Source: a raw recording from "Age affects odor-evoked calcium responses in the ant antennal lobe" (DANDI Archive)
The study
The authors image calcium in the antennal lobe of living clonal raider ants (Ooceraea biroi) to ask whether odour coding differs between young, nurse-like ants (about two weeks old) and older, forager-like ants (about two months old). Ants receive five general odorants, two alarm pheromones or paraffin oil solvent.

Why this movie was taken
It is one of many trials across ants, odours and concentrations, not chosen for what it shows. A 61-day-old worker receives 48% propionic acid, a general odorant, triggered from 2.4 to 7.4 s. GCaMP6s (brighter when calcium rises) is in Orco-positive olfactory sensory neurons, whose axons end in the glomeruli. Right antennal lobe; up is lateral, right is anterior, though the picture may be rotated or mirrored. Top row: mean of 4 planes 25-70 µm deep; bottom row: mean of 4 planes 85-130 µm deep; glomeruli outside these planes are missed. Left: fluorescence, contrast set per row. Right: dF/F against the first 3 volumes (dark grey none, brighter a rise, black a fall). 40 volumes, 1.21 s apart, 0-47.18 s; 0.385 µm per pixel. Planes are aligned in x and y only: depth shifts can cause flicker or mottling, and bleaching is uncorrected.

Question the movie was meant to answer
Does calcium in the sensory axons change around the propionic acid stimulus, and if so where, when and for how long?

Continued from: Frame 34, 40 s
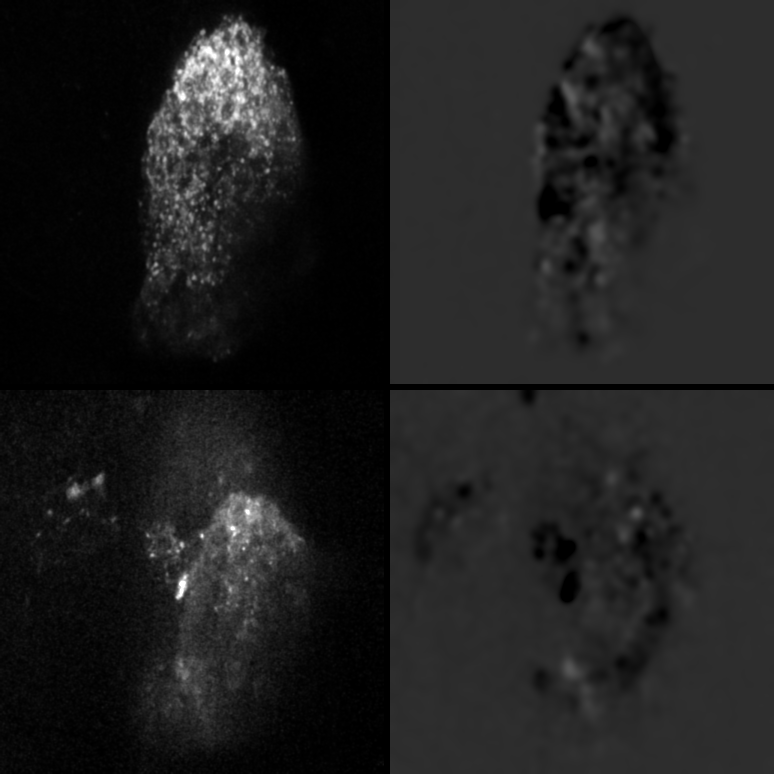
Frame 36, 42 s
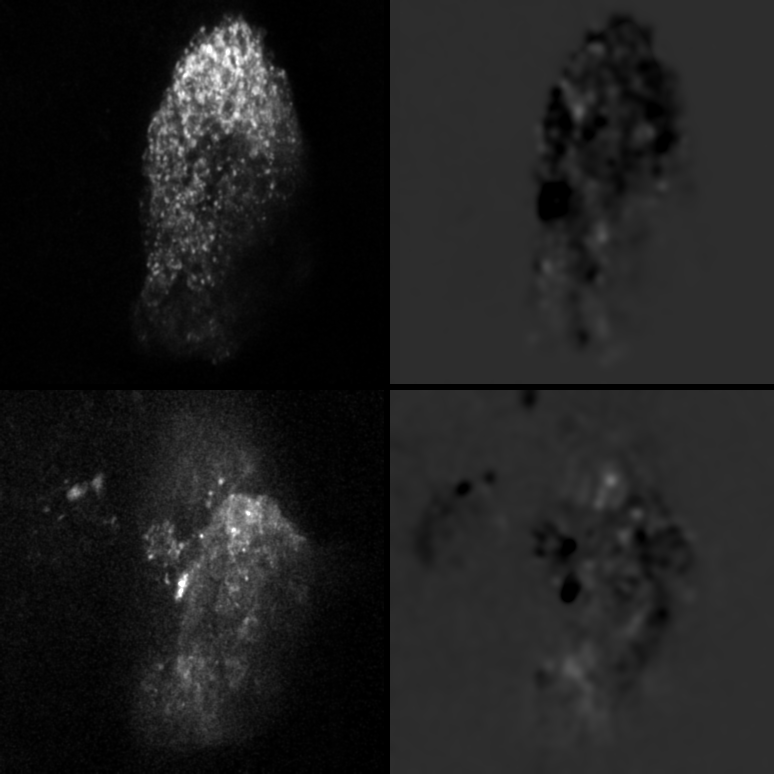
The main posterior group of sensory axons remains dim about 35 s after propionic acid ended, even as the lobe slips once more around it. From 40 to 41 s the lobe changes only modestly, then by 42 s the superficial terminals rearrange at once: dark blots medial to the large posterior one largely fade, the more lateral posterior loss narrows, and the medial bright patch shrinks to a small spot. Labelled granules reappear beyond the deep lateral tip, as at 27 and 34 s, which supports tissue returning to an earlier depth over new firing.

This slip brings most superficial granules back near their resting layout, yet the posterior loss becomes rounder and more even, close to the shape expected if one glomerulus's axons fell quiet. Its terminals are about 36% below rest, against about 17% for those around them. A loss that stays when the tissue realigns favours lasting inhibition, although a residual depth offset or local bleaching could contribute. The deep medial rise broadens again, reversing its weakening at 40 s; slow activity is possible, but it too follows the movement. No calcium rise can be tied to the acid.

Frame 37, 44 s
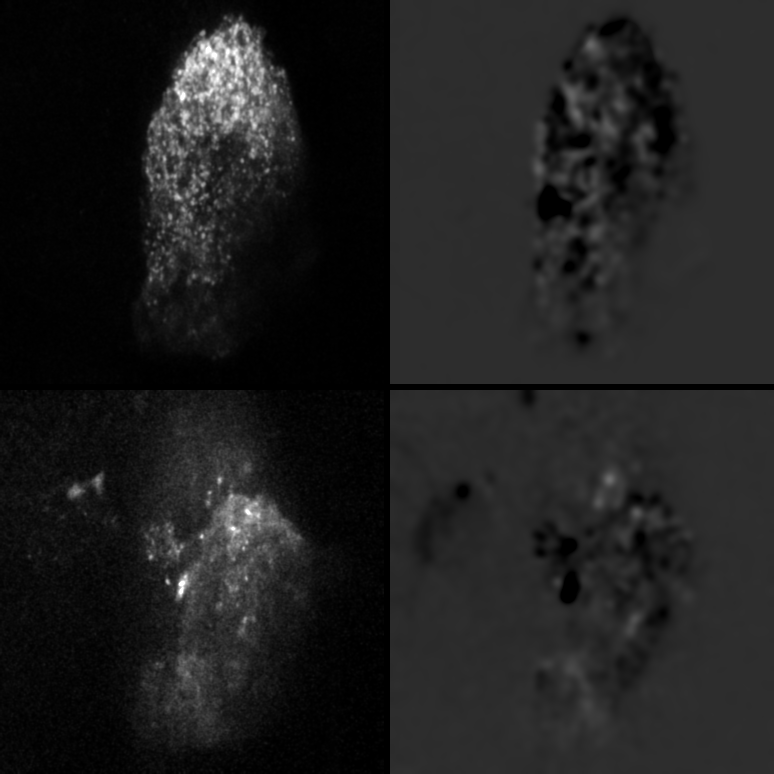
The lobe shifts again between 42 and 44 s, and the Orco-positive axons still show no calcium rise attributable to propionic acid, about 36 s after it ended. Coarse light-and-dark grain spreads through the superficial terminals: dark blots return medial to the large posterior one, the anterior loss lengthens, a new one appears at the lateral tip, and a thin light rim borders the posterior edge. Gains and losses this closely interleaved, within areas smaller than a glomerulus, fit granular terminals sliding past their baseline positions, probably with some local deformation.

The large posterior loss becomes lobed and extends medially, so movement clearly shapes its outline, but its core darkens further, to about half its resting fluorescence, instead of breaking up into grain like its surroundings. A quiet glomerulus overlaid by displaced neighbours would look like this. What remained of the medial bright patch blends into the grain. In the deep planes, granules beyond the lateral tip persist while the broad medial rise weakens. Weak axonal activity could still hide beneath this movement.

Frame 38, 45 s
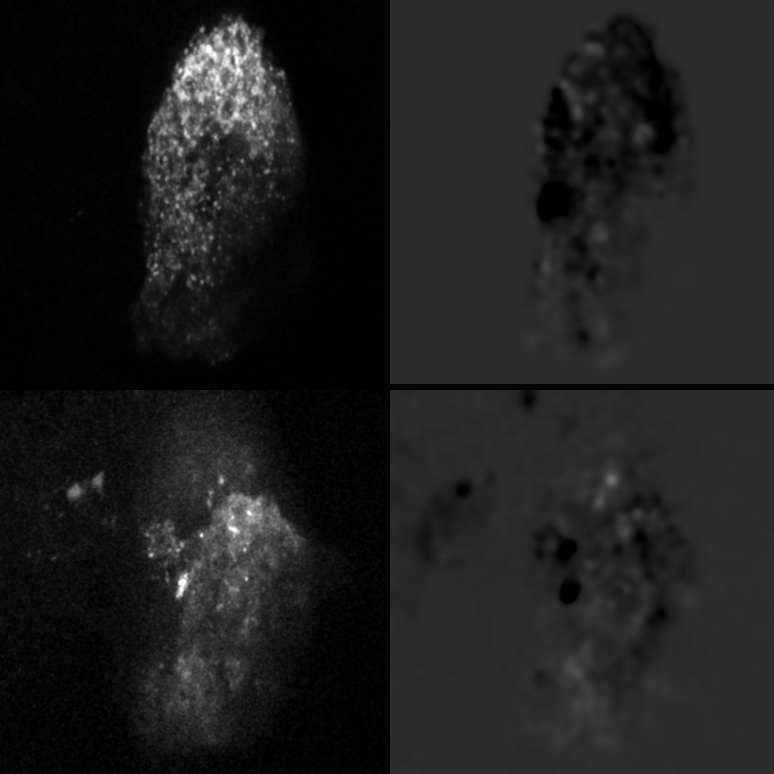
The lobe slips again between 44 and 45 s, this time toward an arrangement it has held before, and about 37 s after propionic acid ended no group of Orco-positive axons shows a calcium rise that can be tied to it. The coarse light-and-dark grain among the superficial terminals smooths out, the blot at the lateral tip gives way to thin curved losses along the lateral and anterior margin, partly recalling the rim at 39 s, and a small spot brightens again near the former medial patch. Terminals returning to an earlier depth explain this better than new firing.

The large posterior loss drops its medial lobe and becomes compact and rounded, much as at 42 s, with its terminals just over 40% below rest and those nearby about 20% below. Because the surrounding granules are again close to their resting layout, lasting quiet in one glomerulus's axons is a better explanation than a glomerulus sliding out of the imaged planes, though some displacement or bleaching may add to it. In the deep neuropil, the anterior streak fades while a diffuse medial rise strengthens slightly, too broad to assign to one receptor's axons.

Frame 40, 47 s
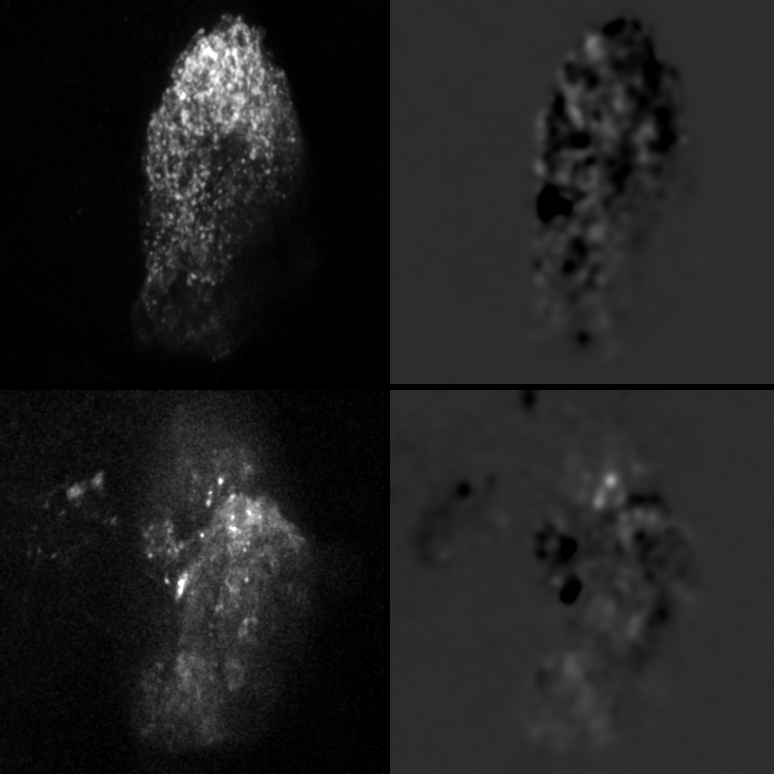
The lobe holds nearly still from 45 to 46 s, then slips once more, and the trial ends about 40 s after propionic acid with no calcium rise in Orco-positive axons that can be tied firmly to the odour. At 47 s coarse light-and-dark grain spreads again through the superficial terminals, a blot returns at the lateral tip and the large posterior loss regains a lobe pointing into the neuropil, much as at 44 s. In the same volume, labelled granules beyond the deep lateral tip brighten beside a dark margin, while the deep medial rise spreads and softens. Such a return at both depths fits displacement rather than firing.

The main posterior loss outlasts every slip and ends about half below rest. It also began during the pulse, recurred at the same place in another acid trial of this ant, and was absent with solvent, so propionic acid has probably suppressed activity in these axons, though movement prevents a clean measure of how much or for how long. The worker may thus register the acid partly as a drop in ongoing signalling; unimaged glomeruli or unlabelled ionotropic-receptor neurons could carry more.

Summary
Orco-positive sensory axons carry antennal odour signals into antennal-lobe glomeruli, where calcium entry normally drives transmitter release and would brighten GCaMP6s. In this older worker, the terminals form a dense granular mesh at 0 s and show no strong glomerular rise during propionic acid (2.4-7.4 s) or just after it. Fine lobe-wide dimming is present by the trigger, too early for odour-evoked calcium. A rounded posterior loss stands out near 7 s, reaches about 27% below rest by 11 s while the lobe as a whole is only about 3% below, and is about 50% below at 47 s; an anterior group dims too. A weak, patchy anterior rise occurs at about 6-10 s. A medial patch brightens from about 15 s, reaches about 50% near 21 s and largely fades by 39 s, tracking a slide of nearby terminals by about 0.8 µm. From 22 s onward, terminals often change in steps, sometimes at both depths, and earlier patterns recur (34 s resembles 31 s; 47 s resembles 44 and 34 s), so the lobe is also shifting repeatedly through the imaged planes.

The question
Calcium in the sensory axons probably does change, but mainly downward. The best candidate is loss in posterior terminals, from about 7 s to the end of the trial, with further loss near the anterior edge. The posterior loss has support beyond this trial: another propionic acid trial of the same ant gives a closely matching superficial pattern at 6-10 s, whereas a paraffin oil trial does not, and in a second acid-treated ant, whose lobe barely moved, terminals in similar posterior and anterior positions dim by up to about 40-50% with their granules still in place. Late in this movie the posterior terminals stay dim even when the surrounding granules return near their resting layout (39, 42 and 45 s). Inhibition is therefore likelier than displacement alone, but both acid trials of this ant also share a slide of the tissue, so the size and duration of the loss are uncertain. There is no strong excitation in these planes; the 6-10 s anterior rise is weak, though it recurs in the repeat and not with solvent. The late medial patch is better explained by movement. Unimaged glomeruli and unlabelled neurons remain outside the answer.

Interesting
1. Posterior terminals lose fluorescence late in the pulse and stay dim for 40 s. Prolonged inhibition of a receptor's axons is the likely reading, with moderate confidence; in flies, inhibitory odours can lower constitutive receptor activity (PMC5676773), and acetic acid can inhibit antennal neurons without a calcium rise in Orco neurons (PMC6957311). Repeated acid and solvent trials with a calcium-insensitive red marker in the same axons, plus antennal recordings, would test this.

2. The lobe slides early and later revisits earlier positions, as at 31 and 34 s or 44 and 47 s. The early slide recurs in this ant's other acid trial but not in its solvent trial, so the acid may provoke movement; confidence is high for movement, low for its cause. Faster imaging of that marker alongside muscle or heartbeat recordings would test it.

3. A thin branched process beside the deep lobe is distinct at 0 s, largely lost at 11 s while two bright bodies remain, and punctate at 40 s. It may be a labelled neurite outside the lobe, probably changing visibility through depth shifts; its identity is uncertain. A fine depth stack, then GFP and neuronal immunostaining, could trace it.

